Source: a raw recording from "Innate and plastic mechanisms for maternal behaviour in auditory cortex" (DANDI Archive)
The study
Mouse pups away from the nest emit ultrasonic distress calls, and virgin females can learn to retrieve them while co-housed with a mother and litter. The authors image auditory cortex of female mice during tones, pup calls and tempo-morphed calls, and ask how much of the cortex's sensitivity to calls is innate and how experience and oxytocin shape it.

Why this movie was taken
It is one of many recordings in a series that imaged this female before co-housing, at first retrieval, and 24 and 48 h later. This one is from 24 h after she first retrieved. Two-photon imaging in vivo shows a calcium indicator (type not recorded) in excitatory neurons; a cell brightens as calcium rises with firing. Prototypical calls (most common interval between syllables) and non-prototypical calls were played; the session label lists j1a and j3a (non-prototypical) and j8a (prototypical), but sound times are not stored. One grey panel, about 0.26 s per frame, 59 s cut from within a recording of about 5 min. Frames are a 3-frame running mean (0.8 s), lightly smoothed, with fixed contrast; brief events are blurred in time. Motion and bleaching are uncorrected. Scale and orientation are unknown. The clip was not chosen for its content and may be uneventful.

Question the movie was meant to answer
Which excitatory cells, if any, change brightness while pup calls are played, and when?

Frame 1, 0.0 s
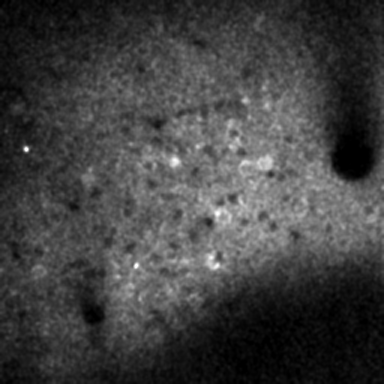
The excitatory neurons of this female's auditory cortex sit in a dense felt of their own dendrites and axons, and that neuropil supplies most of the diffuse indicator signal here. When a neuron fires, calcium enters through voltage-gated channels, binds the indicator and brightens the soma, then is pumped out over a second or so; single spikes may be lost in the 0.8 s averaging. The experiment asks which of these cells respond to pup calls with typical or altered syllable timing, one day after she first retrieved a pup.

At this moment most somata barely stand out from the neuropil, which fits the sparse firing known from auditory cortex. A few are brighter: a pair of neighbouring cells right of centre, one a ring with a dim nucleus and the other more filled, an isolated cell to their left, a ring-shaped soma in the lower centre and a small cluster below it. The most conspicuous structure is not a soma but a compact point near the left edge, probably a dendrite crossing the plane and perhaps already active. One frame cannot separate recent firing from high indicator expression, and a filled nucleus often marks the latter. The small dark holes are probably unlabelled cells, indicator-free nuclei or capillaries in cross-section. Blood vessels probably cast the large shadows, including the dark lower corner, where activity would go undetected. Whether a call is playing is unknown, so this is only a reference.

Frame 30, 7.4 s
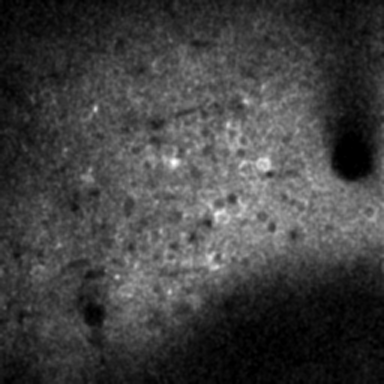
One excitatory neuron near the top of the field fires strongly, almost certainly a burst. Indistinguishable from neuropil at 0 s, by 1.3 s its soma and several radiating dendrites stand out. Calcium probably enters the dendrites as action potentials spread back from the soma, perhaps aided by local dendritic channels. By 2.6 s the dendrites have mostly faded while the soma still glows, and by about 5 s it is close to the neuropil. Thin dendrites clear calcium faster because they have more membrane per volume.

The star-shaped cell is not active alone. At 1.5–2.3 s a curved dendrite and several short processes beside the large shadow light up, overlapping its burst. Around 3.1 s a winding dendrite on the left brightens with two compact spots near it, and at about 5.9 s two further points flash together near the left edge. These are probably dendrites of other neurons whose somata lie out of view, and structures that brighten in step may be branches of one cell. Without sound times, each episode could be a call response or spontaneous firing.

The plane slips briefly near 4.9 s, and the brighter cell of the right-hand pair later shows a dim nucleus, so its earlier filled look was probably focus rather than high expression. Most other somata stay near baseline.

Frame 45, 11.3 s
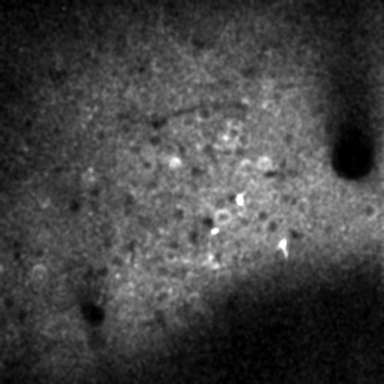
Three compact structures in the lower centre fire up together after a quiet stretch. They are absent or barely visible at 10.0 s, bright by 10.8 s and larger and brighter by 11.3 s, so calcium is probably still accumulating through a sustained burst or dendritic spike. All three are smaller than the ring-shaped somata and show no dark nucleus, and the one nearest the large shadow tapers into a short process. They are therefore probably thick dendrites crossing the plane, either branches of one out-of-view neuron, which would explain the shared onset, or several neurons driven by a common input such as a call. Small somata cut off-centre remain possible.

The ring-shaped soma between two of them does not brighten, so the activity is selective. The thin vessel shows more of its length now, suggesting a slight focal shift, but a faint streak already marked one site at 9.2 s, and neighbouring somata change little, which favours real calcium entry. The isolated bright cell stays bright throughout, consistent with high indicator expression.

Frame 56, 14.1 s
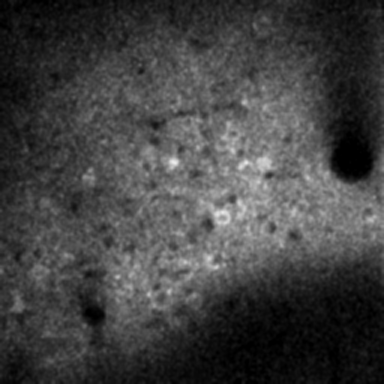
The calcium signals in the three compact structures die away at different speeds, so their shared onset does not carry through to a shared decline. The smallest, beside the ring-shaped soma, is gone by about 12.3 s. The tapered one near the shadow shrinks to a faint point by 12.8 s, and the uppermost lasts until about 13.1 s. They shrink as they dim, as expected when calcium is pumped out of slim processes. Branches of one neuron could still differ like this through calibre or local calcium entry, but separate neurons are now at least as plausible.

A fourth, elongated process to the lower left lights up by 11.5 s, about a second after the others began, peaks near 12.0 s and has almost vanished by 12.8 s. It becomes nearly as bright as they did while neighbouring structures hold their positions, so calcium entry explains it better than tissue motion. Its separate timing suggests a different neuron.

A triangular soma near the left edge, hardly visible before, brightens from about 13.3 s and is still raised at 14.1 s. The plane slips at 13.6–14.1 s, when the right-hand cell of the pair looks filled again and the vessel changes. Focus may therefore contribute, and it is the likelier reason why the ring-shaped soma stands out slightly more. Without sound times, a call response remains unproven.

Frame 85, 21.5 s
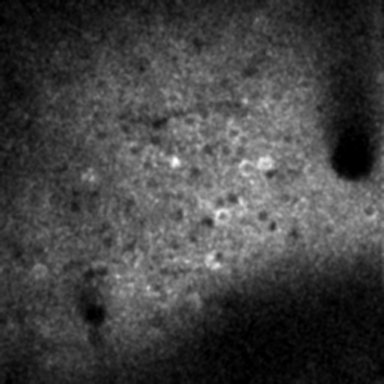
Several excitatory neurons become active in this stretch, some as visible somata and others only through dendrites in this plane. From about 14.6 s a long, bent process and shorter ones beside the ring-shaped soma light up, with a bright point near the large shadow; most have faded by 16.6 s. A second ring-shaped soma beside the small cluster brightens with them, peaking at 14.8 s and half gone by 15.6 s, and its dark nucleus stays visible, so at least one soma in view joins the episode. The triangular soma near the left edge brightens again and is strongest at 16.1–16.4 s, while the plane is steady, which makes its activity much more convincing. It is back near baseline by 17.9 s.

The star-shaped neuron near the top follows with a weak event at 18.2–18.7 s, its branches showing faintly along with the soma, so it probably fired only a few spikes. At 18.9–19.2 s two compact spots glow between the isolated bright cell and the right-hand pair, with fainter points to the lower right, and these are gone by about 20.2 s. The streaks are probably dendrites running within the plane, and the spots dendrites crossing it. Different cells are therefore recruited from one episode to the next. Shared input, including a call, could synchronise several of them, but so could spontaneous network activity.

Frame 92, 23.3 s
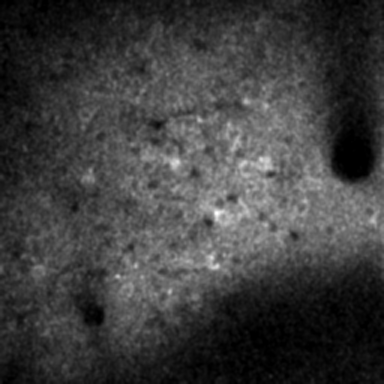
The imaging plane slips to a slightly different depth in the cortex, so most of the change by 23.3 s is anatomy rather than firing. The ring-shaped soma in the lower centre and the brighter cell of the pair begin to lose their clear dark nuclei from about 22.5 s. The larger change comes at 23.0–23.3 s, when several dark holes fade while others appear, the isolated bright cell turns dimmer and blurred, and a thin process comes into view above the pair. Synchronous firing would brighten cells without rearranging the holes. The brain probably moved with breathing, posture or, if she is awake, a body movement.

One soma beside the thin vessel is a probable exception. It appears as a ring with a bright lower edge by 22.3–22.5 s, peaks at 22.8 s and has faded to a faint point by 23.3 s. Its rise comes before the main slip, while most neighbouring structures still look as they did, so a brief calcium transient is somewhat likelier than passage through the plane, although its fading coincides with the slip.

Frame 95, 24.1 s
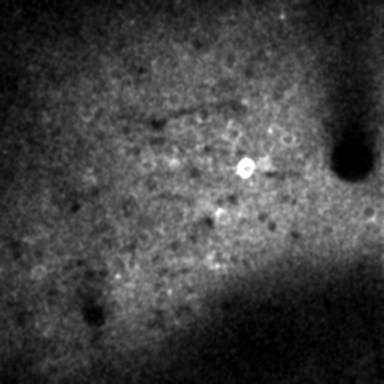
The left-hand neuron of the right-hand pair fires hard, giving the strongest somatic calcium signal so far. It blends with the neuropil at 23.6 s, stands out as a bright ring by 23.8 s and is brighter and thicker at 24.1 s. Calcium is probably entering during a burst of action potentials. The ring fits an indicator kept mostly out of the nucleus, though the dark centre is now shrinking, perhaps from glare. The averaging could turn an abrupt onset into this stepwise rise.

The plane is still displaced at this point: the isolated bright cell remains dim and the touching partner blurred, even though the thin vessel has lengthened. A shift could change how sharp this cell looks, but not make it far brighter than its neighbours while its partner barely changes. The response is therefore selective, though without sound times it cannot be tied to a call.

A smaller ring-shaped soma and a bright point appear to its upper right in the same frames, from 23.8 s. The earlier plane slip near 14 s did not reveal this soma, so weak firing at about the same time is likelier than refocusing, though not certain.

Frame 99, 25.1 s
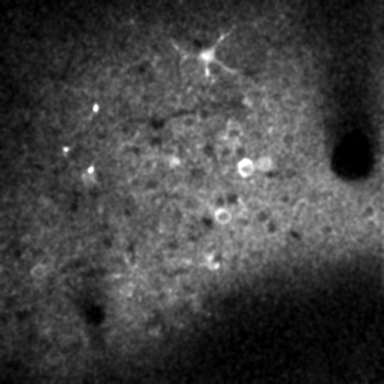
Activity passes to a different set of excitatory neurons as the first cell's calcium falls. The left-hand neuron of the pair stays near its peak until about 24.3 s, then its ring thins and its dark nucleus reopens by 25.1 s. Calcium is probably being cleared as firing slows or stops, and the reopened nucleus supports glare as the cause of its earlier narrowing. The smaller ring-shaped soma to its upper right has already faded.

The star-shaped neuron near the top, in the same place as the cell that fired at 1.3 s, appears faintly at 24.3 s and is bright by 24.8 s. Its soma and dendrites brighten together, as expected if spikes spread back into the branches. A thin stretch toward the vessel fades by 25.1 s while the soma stays bright, again suggesting faster dendritic clearance.

Three compact points on the left emerge at 24.6 s and keep brightening, one against a dim soma. Two of them flashed together near 5.9 s without the third. Those two may therefore be dendrites of one neuron, with the third belonging to another cell that is also active now. A common input, such as a call, could recruit these cells at different delays, but spontaneous activity fits too.

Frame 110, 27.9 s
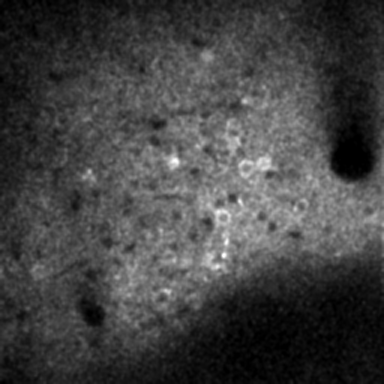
The neurons that fired around 24–25 s are now clearing calcium with no visible second burst. The star-shaped neuron repeats its earlier sequence: its branches are mostly gone by 25.6 s, while the soma fades more slowly and still glows faintly at 27.9 s. This second decay strengthens the case for faster clearance in thin dendrites. The left-hand neuron of the pair dims steadily until about 26.6 s, ending no brighter than its partner, so its earlier ring was activity rather than high expression.

The three points on the left peak by about 25.1 s and then fade unevenly. Two are nearly gone by 26.6 s, while the uppermost lingers as a thin streak until about 27.4 s, so calibre or firing probably differs between them.

At 27.9 s a beaded process lights up below the ring-shaped soma, near earlier dendritic flashes. It is probably a dendrite weaving through the plane, newly active. However, the vessel fades and other rings appear around the same time, so a focal shift may contribute.

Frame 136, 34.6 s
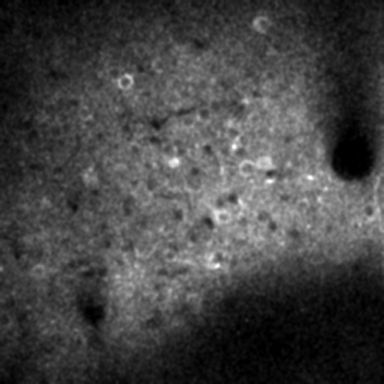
Two waves of activity recruit different neurons. By 28.4–28.9 s the beaded process has brightened into a nearly continuous dendrite, making a focal shift a poor explanation for it. A long, winding dendrite and two compact spots to the lower left are also lit, with a short streak between the two groups. The winding dendrite, both spots and the short streak were lit together near 3.1 s as well, without the beaded process. They are therefore probably branches of one neuron, or of cells that share their drive, while the beaded dendrite belongs to a different one. In other cortex, sibling branches of one pyramidal neuron's apical tuft usually carry the same calcium events (PMC6974354). The group beside the large shadow that lit at 1.8 s also reappears weakly at 28.4 s. The winding dendrite has vanished by 30.2 s and the beaded one is nearly gone, while the spots shrink and persist as points at 31.2 s; they are probably thicker dendrites clearing calcium more slowly.

After a quieter stretch, two somata near the top appear at 34.6 s as rings with dark nuclei, absent at 33.5 s. Points also flash near the right-hand pair and toward the round shadow. Some refocusing is evident, but the thin vessel looked similar at 28.9 s without these rings, so firing is likelier. Shared input, perhaps a call, could synchronise them, but so could spontaneous network activity.

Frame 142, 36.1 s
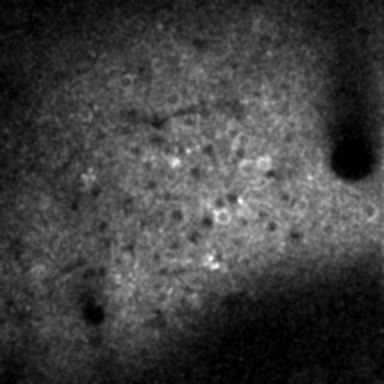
The two neurons near the top are clearing calcium after their shared activation. Both rings stay bright until 34.8 s, dim together by 35.1 s and are only faint outlines by 35.6 s. The thin vessel stays in view throughout, which strengthens firing over refocusing. Their matched rise and fall suggests brief bursts driven at about the same time, although a call cannot be identified as the cause.

Dendrites elsewhere follow their own timing. The point just below the right-hand pair is gone by 34.8 s, while the one near the round shadow swells into a short streak by 34.8–35.1 s, then fades by 35.8 s. A forked process beside the lower ring-shaped soma becomes clearest at 35.3–35.6 s, leaving a bright point at one arm by 36.1 s. It is probably a dendritic branch point, active later. That soma and the right-hand cell of the pair also show clearer rings, so a slight focal shift may contribute to the fork's appearance.

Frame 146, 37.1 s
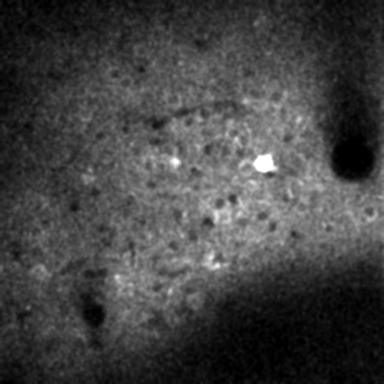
The right-hand neuron of the pair fires abruptly, giving the strongest somatic calcium signal so far. Its ring is only slightly brighter at 36.9 s, yet by 37.1 s the whole soma glows with a short stub at one edge, probably the base of a dendrite. A dense burst of action potentials probably opened many voltage-gated calcium channels at once. The display is saturated, so the lost dark nucleus does not show calcium or indicator entering it, and the true peak is unknown. The cell was already brighter than its partner at rest, so higher expression may enlarge the signal, but it clearly responds.

Its touching partner, which fired near 24 s, stays at baseline, so neighbours are recruited independently here. Elsewhere the lower ring-shaped soma blurs and the vessel lengthens, indicating a slight focal shift too small to explain this flash. The bright point on the fork fades by 37.1 s, through calcium clearance or that shift. A call trigger remains unproven.

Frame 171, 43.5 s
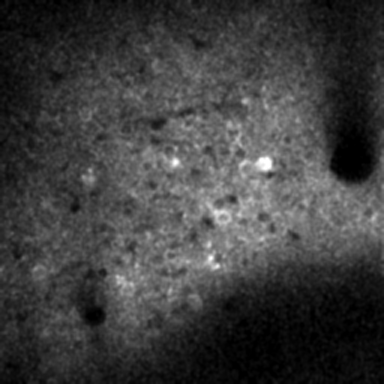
The right-hand neuron of the pair stays bright for over six seconds, probably because it fires again rather than because it clears calcium unusually slowly. Its soma is largest at about 37.6 s, when the stub and a thin beaded process running to the soma from above also light up. The centre of the soma is too bright for the display until about 43.5 s, hiding its true course, but its unsaturated rim tells more. The rim falls below half of its peak by about 38.7 s, as fast as other active cells, then swells again at 39.7–39.9 s and faintly at 43.0 s while the plane is steady. The stub repeats the second rise. Further bursts are the simplest explanation. High indicator expression could still make the cell brighter and lengthen the saturation.

By 43.5 s the soma has shrunk and regained some grey texture, still above its earlier level. Its touching partner stays at baseline throughout, so the drive remains selective.

In other work, sparse auditory cortex cells fire prolonged high-rate bursts to a sound the mouse has learned (PMC7459331), but without sound times nothing here identifies such a response. A short process near the lower ring-shaped soma is clearest around 38.1 s and gone by 39.2 s, probably a briefly active dendrite. That soma's clearer ring accompanies small focus changes, so firing is not established.

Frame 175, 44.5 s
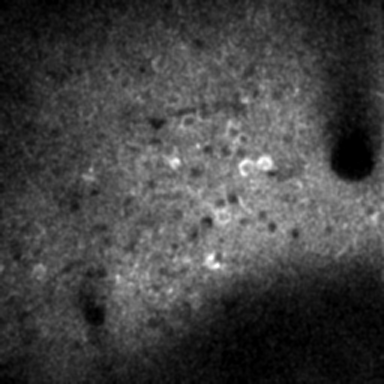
The left-hand neuron of the pair fires again, about 7 s after its touching partner. Its ring is dim through 44.0 s, brightens clearly by 44.3 s and is stronger still at 44.5 s, with its nucleus dark, so calcium is probably entering during a burst. The signal is much weaker than near 24 s, which suggests fewer spikes. The long delay argues for separate drive to the two neighbours rather than a shared event.

The right-hand neuron is now clearing calcium without further rises: its soma dims and a darker nucleus reopens from 44.0 s, which supports saturation and glare, rather than nuclear calcium, as the reason it looked filled.

Dark holes and faint rings near the thin vessel sharpen too, so the plane has shifted slightly. That may accentuate both nuclei, and explain the thin process beside the lower ring-shaped soma, but hardly the left-hand cell's rise. Its earlier burst also coincided with a slip, so movement-related activity is possible. However, the slip now is small, and clearer ones near 5 and 14 s passed without this cell firing, so the link is weak. A call remains equally unproven.

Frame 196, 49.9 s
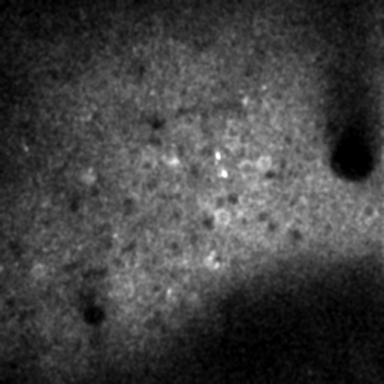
The left-hand neuron of the pair clears this burst quickly. Its ring is close to baseline by 45.6 s, whereas its earlier burst took about two seconds to fade, so it probably fired fewer spikes this time. Its partner finishes its long recovery, returning to a modest ring.

Activity then appears mainly in compact processes. Two points low on the left are lit at 45.6 s and gone by 47.1 s, and another near the left edge flashes at 48.1 s and fades. The strongest event comes at 49.2 s: two spots between the isolated cell and the pair, absent at 48.1 s, saturate together and are shrinking by 49.9 s. They lie about where two spots glowed at 18.9 s, so the same structures have probably fired again. Their repeated pairing, with a faint bridge now between them, favours one dendrite weaving through the plane, or two branches of one neuron, though glare could form the bridge.

A slight focal shift at 49.9 s may hasten their fading, but not explain their onset. A call trigger remains unproven.

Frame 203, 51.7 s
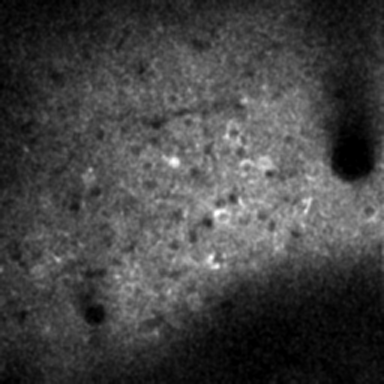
The two paired dendritic spots finish clearing their calcium, the upper one slightly ahead. By 50.2 s the upper is a faint point while the lower still glows, and by 50.4–50.7 s little is left of either. The plane is most displaced at just this time, 49.9–50.4 s, so defocus must remove some of their light. Even so, they take about a second from peak to half brightness, much as they did near 19 s when the plane was steady, so calcium clearance explains most of the fading. Unequal decay is compatible with branches of one neuron differing in calibre.

From 50.7 s the plane settles back: the thin vessel lengthens, dark holes sharpen, and the pair, the lower ring-shaped soma and a ring above them show clearer nuclei. These somata, and the now more compact isolated cell, therefore need not be firing. The short process beside the lower soma appears with this return and persists, so it too may simply have come into focus.

A hooked process below the round shadow is a better candidate for activity. It is absent at 51.5 s and bright at 51.7 s, after the nearby rings had already sharpened, so it is probably a dendrite filling with calcium. No call can be assigned.

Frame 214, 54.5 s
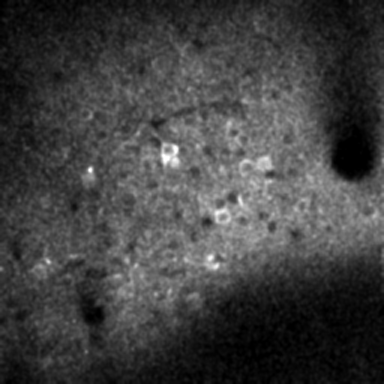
A previously quiet excitatory neuron touching the isolated bright cell now fires hard. At 54.0 s it is only a faint ring around a dark nucleus; by 54.5 s its cytoplasm is very bright while the nucleus stays dark, so calcium is probably entering during a burst. A thin process running from the soma toward the vessel's end lights up with it, probably a dendrite invaded by back-propagating spikes, and a faint branch continues to the left. The isolated cell does not brighten, again showing selective recruitment of neighbours. A point on a dim soma farther left flashes at the same time, which could reflect shared drive or coincidence.

Earlier, the hooked process grows into a long, curved bright dendrite at 52.2 s, with beads below it and a separate streak at lower left. The beads and streak are gone by 52.7 s, and the long dendrite is faint by 53.3 s. The vessel and nearby rings change little meanwhile, which strengthens dendritic calcium over refocusing. No call can be assigned.

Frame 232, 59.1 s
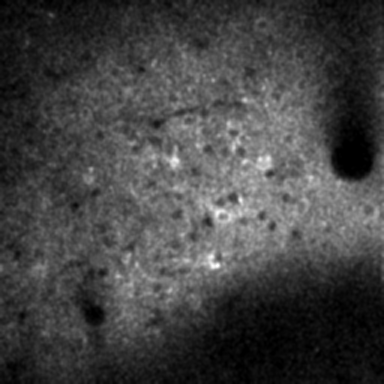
The neuron touching the isolated bright cell loses most of its calcium signal quickly. By 55.3 s its soma is only a faint ring and its dendrite has gone, and by 56.1 s it is close to the neuropil, which suggests a short burst. However, the pair's rings dim and blur at the same time, around 55.3–55.6 s, so a small slip of the plane probably makes its decline look faster than it was. The isolated cell stays bright, in keeping with high expression. The point on the dim soma farther left outlasts the burst, still bright at 55.3 s and faded by 56.1 s. It also flashed near 25 s, when this neighbour did not, so the two need not share their drive.

Activity then becomes sparse. A compact point low in the field, probably a dendrite crossing the plane, is bright at 56.8 s and fades over about 1.5 s. At 57.9–58.4 s the small ring-shaped soma above and right of the pair brightens again, more strongly than near 24 s, while its neighbours change little. This repeat makes firing the best reading of both events. It has largely faded by 59.1 s, when the pair's left-hand cell also loses its ring, so a focal shift may have hastened that loss.

Over the clip, individual neurons fired selectively, often within short shared episodes, but without sound times none can be called call-responsive.

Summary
Excitatory neurons in this female's auditory cortex fire sparsely. A burst lets calcium in through voltage-gated channels, the indicator brightens the soma and often its dendrites, and pumps then restore baseline. Most somata stayed near neuropil level throughout, while a few fired, often grouped in short episodes with quiet gaps between. A star-shaped neuron near the top was active at 1.3 s and 24.8 s, and weakly at 18.4 s. A triangular soma near the left edge was active at 13.3–17.4 s, and a ring-shaped soma near the large shadow at 14.8 s. In the pair right of centre, the left-hand neuron fired near 24 s and 44.3 s. Its partner fired at 37.1 s and probably again near 39.7 s. A smaller soma above the pair brightened at 24.3 and 58.1 s, two neurons near the top together at 34.6 s, and one beside the isolated bright cell at 54.5 s. Compact or winding processes flashed in between, notably at 1.8, 3.1, 5.9, 10.8–11.3, 15, 19, 28.9, 49.2 and 52.2 s. They are probably dendrites, many from neurons whose somata lie out of view. Brief slips of the plane, clearest near 4.9, 14, 23.3–24.6 and 49.9–50.4 s, changed which rings were visible and make the weaker events uncertain.

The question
The movie answers this partly. It shows which cells changed brightness and when, but not whether calls caused it, because sound times are missing. The clearest somatic events are the left-hand neuron of the pair (23.8–24.3 and 44.3–44.8 s), its right-hand partner (from 37.1 s), the star-shaped neuron (1.3 and 24.8 s), the triangular soma (to 16.4 s), the two upper neurons (34.6–34.8 s), the cell beside the isolated one (54.5 s) and the small soma above the pair (58.1 s). No population-wide response appeared; at the busiest moments about eight separate structures were lit at once. Event onsets cluster more than chance would give, partly because one neuron can supply several dendrites. Clips from this mouse during tones at baseline and during calls at 48 h cluster too, so clustering alone does not point to calls. Typical and altered call timing cannot be compared, nor can any effect of experience be judged from one session.

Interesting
1. The right-hand neuron of the pair looked bright for over 6 s. The display clipped its centre, but its unsaturated rim halved within about a second and rose again near 39.7 s and faintly at 43 s, so repeated bursts are likelier than slow clearance. Sparse auditory cortex cells elsewhere fire prolonged bursts to learned sounds (PMC7459331); whether this is such a cell is only a guess. Unclipped traces aligned with sound times, and electrical recording from the cell, would tell.

2. The left-hand neuron's first burst began during a plane slip, and the star-shaped neuron followed within about a second. Movement or arousal could drive them, but the slip at its second burst was small and clearer slips near 5, 14 and 50 s passed without it firing, so the evidence is weak. Motion-corrected traces aligned with sound times, body movement and pupil size would test this.

3. Several groups of processes lit together twice: two spots between the isolated cell and the pair (19 and 49 s), two points on the left (5.9 and 25.3 s), a winding dendrite with two spots lower left (3.1 and 28.9 s), and processes beside the large shadow (1.8 and, weakly, 28.4 s). Sibling branches of one cortical neuron usually share calcium events (PMC6974354), so each group may be one cell, but a shared input would look alike. A volume scan tracing the processes, and their correlation over the full recording, would decide.

